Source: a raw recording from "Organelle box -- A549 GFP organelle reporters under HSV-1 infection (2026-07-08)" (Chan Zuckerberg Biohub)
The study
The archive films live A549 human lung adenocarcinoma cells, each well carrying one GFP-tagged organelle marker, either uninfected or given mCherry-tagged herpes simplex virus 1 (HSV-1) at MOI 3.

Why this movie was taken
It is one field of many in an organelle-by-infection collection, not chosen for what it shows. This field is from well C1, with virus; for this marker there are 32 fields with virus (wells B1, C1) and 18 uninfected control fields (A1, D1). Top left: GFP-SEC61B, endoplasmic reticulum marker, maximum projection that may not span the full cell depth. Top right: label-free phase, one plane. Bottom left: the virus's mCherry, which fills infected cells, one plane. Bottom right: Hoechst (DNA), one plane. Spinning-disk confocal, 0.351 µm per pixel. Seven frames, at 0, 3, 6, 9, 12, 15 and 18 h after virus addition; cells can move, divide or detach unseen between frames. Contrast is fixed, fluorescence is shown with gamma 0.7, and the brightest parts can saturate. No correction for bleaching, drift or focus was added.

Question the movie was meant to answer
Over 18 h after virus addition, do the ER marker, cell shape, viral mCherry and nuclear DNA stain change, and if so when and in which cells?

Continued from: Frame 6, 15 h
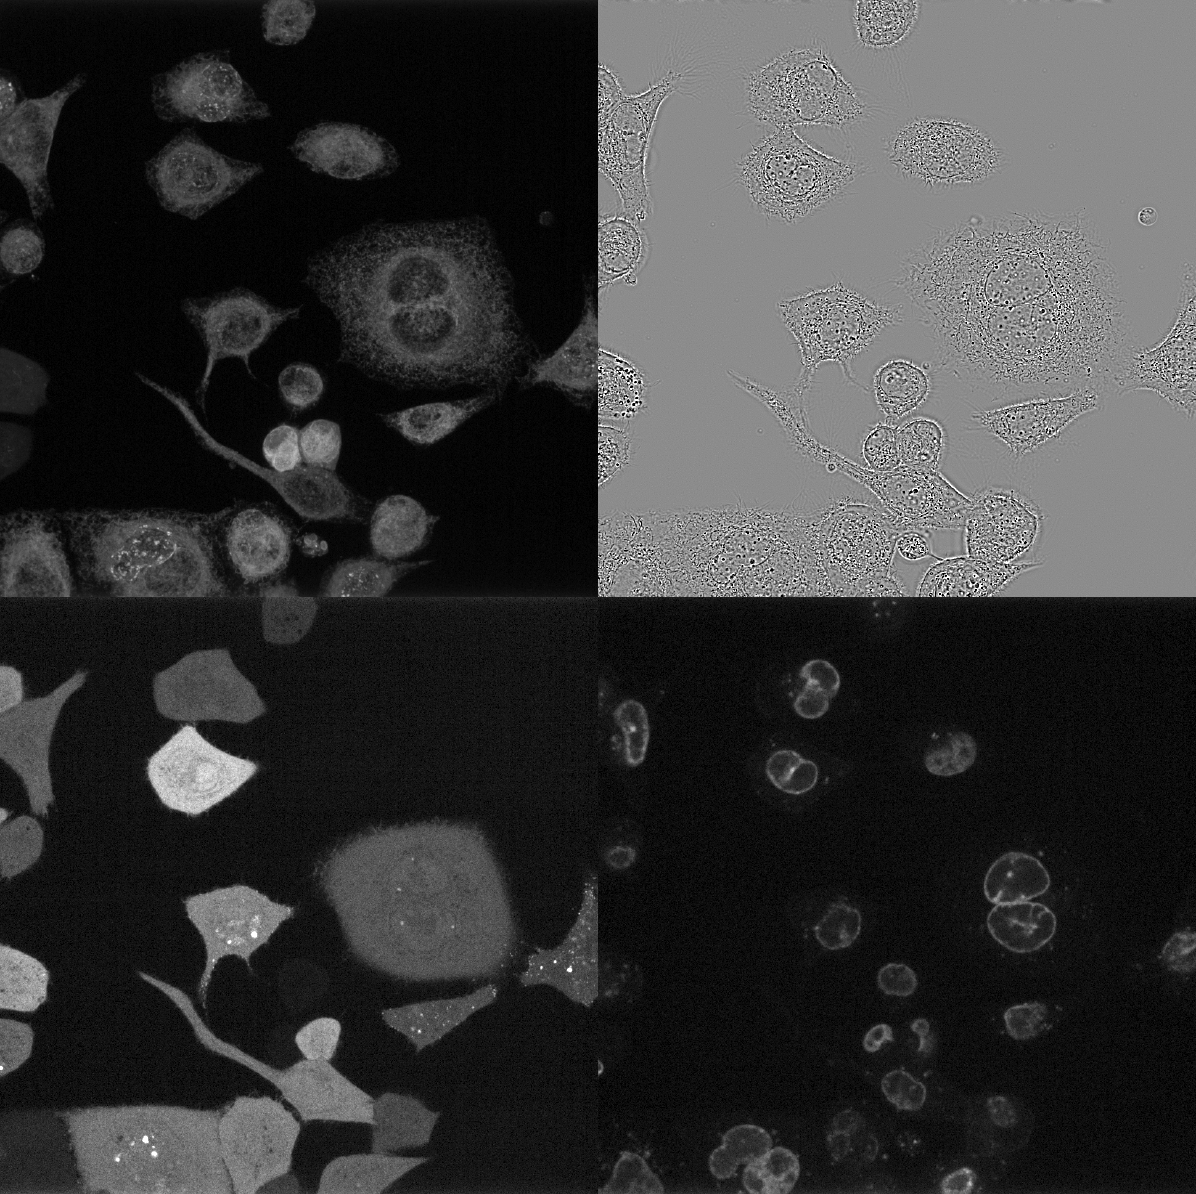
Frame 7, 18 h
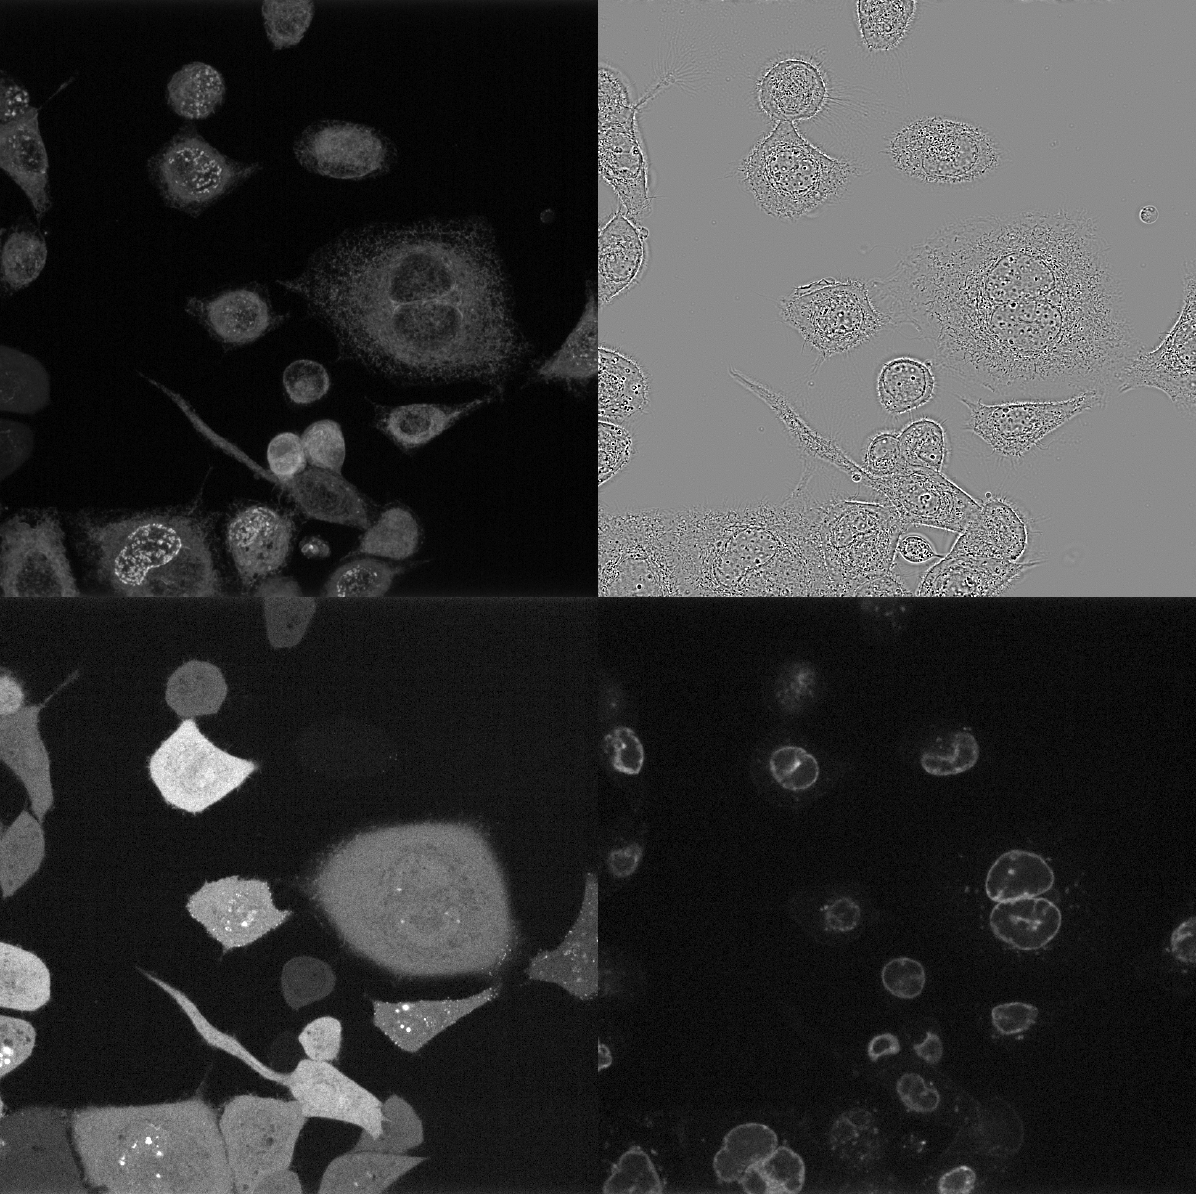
Infection is now visible even in the lens-shaped cell above the giant: its chromatin has moved to a rim with internal clumps while mCherry is barely above background. It therefore no longer serves as an uninfected comparison, and it again suggests that replication compartments remodel the nucleus before much reporter accumulates. The round cell above the sisters is now clearly mCherry-positive with a thin Hoechst rim; the smaller sister's mCherry still lags although its nucleus is hollow.

SEC61B spots have multiplied over the fused cell's bilobed nucleus, its neighbour and the strongest expresser, and mark further cells, including some at the left edge and, weakly, the former disc. The fused cell's second nucleus and the hollow giant still lack them. The strongest expresser was hollow by 9 h, so this ER or nuclear-envelope change probably follows chromatin margination, perhaps during capsid egress. Uninfected wells show no such nuclear clusters. The mCherry bodies do not coincide with the SEC61B spots, and the strongest expresser has few of them, so the two are probably distinct. In the spindle-shaped cell below the giant, mCherry specks have given way to larger bodies.

Shape remains cell-specific: the cell above the strongest expresser has rounded, leaving retraction fibres, and the former disc has drawn in its tails to about its 9 h footprint, while the giant stays spread.

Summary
HSV-1 expresses its genes in the nucleus, replicates its DNA there, and uses the ER and nuclear envelope to make glycoproteins and release capsids. At 0 h these A549 cells were mostly spread, with reticular SEC61B and textured chromatin; one rounded cell had divided by 3 h. Many cells contracted between 3 and 6 h without detectable viral mCherry, while cells in uninfected wells kept spreading. The reporter appeared in a subset by 9 h, when the strongest expressers already had marginated chromatin, probably displaced by replication compartments. By 12 h most cells were positive and several had respread, including the binucleate giant by 15 h, while other cells stayed round. Nuclei continued to hollow and, in the giant, swelled above their starting size. Two lower-edge cells had almost certainly fused by 12 h, and two other pairs probably had by 9 h. From 15 h, SEC61B formed bright spots over some nuclei, more strongly at 18 h. The lens-shaped cell remodelled its chromatin only by 18 h, so infection was strongly staggered; unequal dose, timing or secondary spread could explain this.

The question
Yes for this field: all four readouts change. Shape changes first (3 and 6 h): cell-covered area falls from about 40 to 26% between 3 and 6 h, and falls in other infected fields but not in the uninfected fields compared, so it goes with virus addition, although it reverses in some cells. Viral mCherry appears between 6 and 9 h in the cell near the top, the former disc, the larger sister and lower-edge cells, then in most others by 12 h. Hoechst dims by 6 h more than in uninfected wells; focus may contribute. Chromatin margination is clear from 9 h, reaches the giant by 12 h and the lens-shaped cell by 18 h; such hollow nuclei are not seen in uninfected wells. SEC61B retracts with the cells and forms nuclear-region spots at 15 and 18 h in a subset, as in other infected fields; a perinuclear ring at 9 h also occurs in an mCherry-negative cell. Mock or inactivated inoculum is still needed to separate infection from exposure.

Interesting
SEC61B spots gather over nuclei at 15 and 18 h, after chromatin hollowing, in the fused cell, its neighbour, the strongest expresser and several others. In the fused cell they cover the bilobed nucleus but not the second, in one shared cytoplasm, so the trigger seems local to each nucleus. They could be nuclear-envelope folds formed during capsid egress, or marker aggregates. I am confident of the spots, not of their nature. Lamin and capsid staining, electron microscopy and an egress-deficient (UL31 or UL34) mutant would test this.

Chromatin remodelling can precede strong reporter signal. The giant at 12 h, the lens-shaped cell at 18 h and the smaller sister at 15 to 18 h have marginated or hollow chromatin with little mCherry. Nuclear shape may therefore reveal infection earlier than mCherry; I am fairly confident. Labelling ICP8 or ICP4 with finer time sampling would test it.

Contraction is reversible: the former disc and giant respread while expressing viral genes, but the disc contracted again by 18 h. Uninfected cells imaged in the same way do not contract, so an early adhesion response to virus or inoculum is likelier than imaging stress; the mechanism is uncertain. UV-inactivated virus and adhesion labelling would separate these.

